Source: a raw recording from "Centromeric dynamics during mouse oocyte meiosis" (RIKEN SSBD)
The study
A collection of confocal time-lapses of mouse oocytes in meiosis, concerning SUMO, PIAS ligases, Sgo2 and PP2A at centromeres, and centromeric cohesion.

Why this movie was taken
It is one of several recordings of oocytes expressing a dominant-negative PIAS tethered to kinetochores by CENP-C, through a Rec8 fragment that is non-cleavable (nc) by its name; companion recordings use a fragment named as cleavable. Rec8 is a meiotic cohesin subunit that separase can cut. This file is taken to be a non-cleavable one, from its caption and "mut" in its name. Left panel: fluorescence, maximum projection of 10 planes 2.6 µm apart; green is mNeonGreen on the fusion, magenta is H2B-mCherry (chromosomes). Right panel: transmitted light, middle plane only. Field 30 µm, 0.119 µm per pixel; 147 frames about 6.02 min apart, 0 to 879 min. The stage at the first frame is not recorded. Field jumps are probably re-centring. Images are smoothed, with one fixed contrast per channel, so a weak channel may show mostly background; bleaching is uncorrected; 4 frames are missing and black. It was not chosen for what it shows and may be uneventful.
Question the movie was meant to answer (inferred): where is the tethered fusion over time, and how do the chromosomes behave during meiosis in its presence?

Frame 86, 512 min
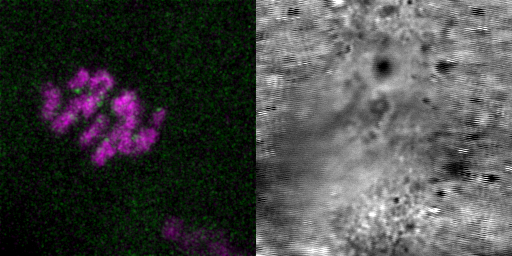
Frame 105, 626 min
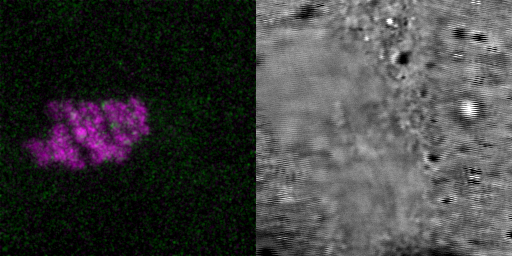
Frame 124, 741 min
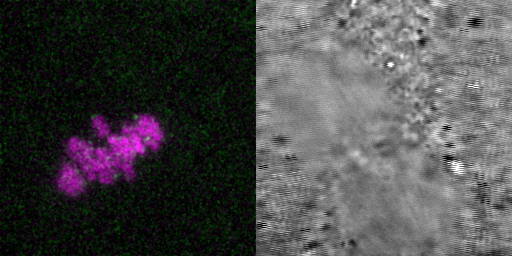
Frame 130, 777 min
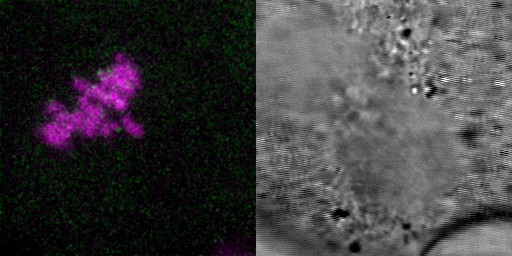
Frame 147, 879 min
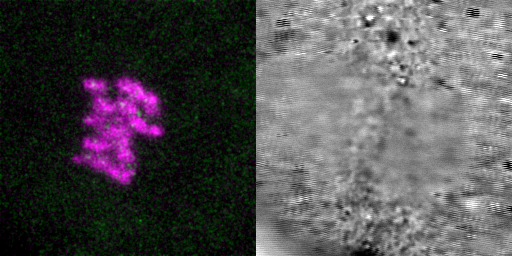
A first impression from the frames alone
A small stray chromosome body travels almost to the pole and back, then a similar one appears on the opposite side. Seen: a body stands clear of the band at 632-638 min and again up to 686 min (isolated at 674 min). It returns, and a similar one is out on the opposite side at 716-722 min. My notes put its H2B at about half that of an average chromosome and its furthest distance at 10-12 µm. Known: a single chromatid has one kinetochore and cannot biorient, so it can be drawn to either pole; stray chromatids that return and switch sides are reported in eggs with partly degraded Rec8 [PMC9858517]. Inference: limited centromeric cohesion loss beside a retained PIAS mutant. One of the smallest dyads with unstable attachment is the main alternative, and identity across gaps is probable, not proven.

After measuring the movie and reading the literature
Stray chromosome body shuttles across egg spindle
In one mouse egg carrying a retained SUMO-pathway blocker at its centromeres, a small chromosome body leaves the aligned chromosomes by up to 12 µm and returns, and a similar one then appears on the other side; it may be a single sister chromatid or simply the smallest chromosome, and this movie cannot decide.

The tests that would decide this finding, one or two centromeres on the stray body and more than 20 bodies in a spread, cannot be run on this movie. The nearest test, H2B content, was run and does not decide.

What is seen is sound. In this one egg, after the first division, a small body leaves the aligned chromosomes: 10-12 µm out at 632-638 min, out again at 668-686 min, near the band at 692 min, with a similar body on the opposite side at 704-716 min. In one 6 min step it falls from 12.2 to 5.1 µm. An earlier excursion and a second body were missed by the first reader. That one body made every trip is not shown. Projection did not create the movement, but it limits the brightness values.

The body holds about half an average dyad, 0.45-0.51 in six of seven frames, stable across thresholds. One chromatid should hold that. So should the dyad of chromosome 19, and the smallest bivalents in the same egg read 0.5-0.7, while a small body in a cleavable egg reads 0.42-0.73. In this egg two half-size bodies never appear together, 0 of 44 frames. A single chromatid is therefore only slightly favoured, about 0.55, over the smallest dyad, about 0.40.

Sibling eggs point towards cohesion loss in part. Late in meiosis II, frames with a body at least 1.5 µm off are 7/44, 29/41 and 10/21 in three non-cleavable eggs and 0/42 and 0/52 in two cleavable eggs. An earlier window gives the cleavable eggs 3/55 and 4/64, and the highest threshold gives one of them 1/52 in the late window, so the contrast is a difference in rate, not presence against absence. Only L10 clearly shows several half-size bodies at once, 17 of 41 frames; 0628 L26 does in 3 of 21. Freed chromatids are thus likely in one of three eggs, about 0.8, and open in the others. Retained PIAS mutant as cause is inference: five eggs, no dose measure, one egg late.

None of it is surprising. Ding et al. 2018, the presumed source, could not be opened; PMC12436617 cites it for PIAS and SUMO maintaining pericentromeric cohesin after anaphase I. The nearest paper I opened, PMC9858517, shows single chromatids dispersing, returning (about 62% within 3 h) and being repositioned to opposite sides in eggs with reduced Rec8. What is left as new is at most this motion in a different manipulation, seen in one egg.

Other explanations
1. Smallest dyad (chromosome 19) with unstable attachment, ~0.40 for this egg. For: expected content 0.46; small bivalents 0.5-0.7 in the same egg and a small body of 0.42-0.73 off the plate in cleavable L44. Against: at the main threshold no cleavable body is 1.5 µm off in 94 late frames.
2. General ill health, delay or fusion dose, rather than cohesion loss; overlaps with 1, not excluded. 0628 L26 had a late anaphase I (about frame 98); L10 and L17 were timed like L46 and L44. Expression level is uncontrolled and H2B contrast is set per movie.
3. Fragment or damaged chromosome, ~0.03; no test available.
4. Projection. The excursion itself is not made by projection, since an isolated body moves off and back over successive frames; an overlying polar body is unlikely, ~0.02, as it shows as a blurred patch elsewhere. The half-dyad VALUE could be: ten planes 2.6 µm apart dim a thin body lying between planes, and overlap in the packed band lowers the denominator. These act in opposite directions and were not corrected.

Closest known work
Nearest opened: PMC9858517. Metaphase II mouse eggs with partly degraded Rec8: single chromatids disperse, ~62% of misaligned ones return within 3 h, and they are frequently repositioned to opposite sides of the equator. Same: leave, return, opposite sides. Differs: Rec8 Trim-Away, no PIAS, and chromatid identity better supported there. Left as new: at most the same motion beside a retained PIAS mutant.
PMC12618256 (opened): tunable REC8 degradation, up to four single, scattering chromatids; different cause.
PMC12436617 (opened): cites Ding 2018 on PIAS; single chromatids when separase escapes cyclin B1 inhibition; different trigger.
PMC8629431 (opened): centromeric REC8 cleavage; context only.
PMC5454377 (abstract only): premature sister separation with age.
Ding 2018 (not opened): presumably includes this movie.

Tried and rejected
- Chromatid versus dyad by H2B amount in L17: undecided, as small bivalents and a small body in a cleavable egg overlap it.
- Small bodies in early meiosis II (frames 79-84, 0.32-0.61) as proof of chromatids: rejected; a high threshold carves pieces off neighbours and the field edge cuts chromosomes.
- Window and threshold choice: varied after the fact. The non-cleavable excess holds in all nine settings at gaps of 1 µm or more, but the cleavable zero does not.
- Centromere counting in green: not possible, near background.
- L14: chromosomes leave the field.

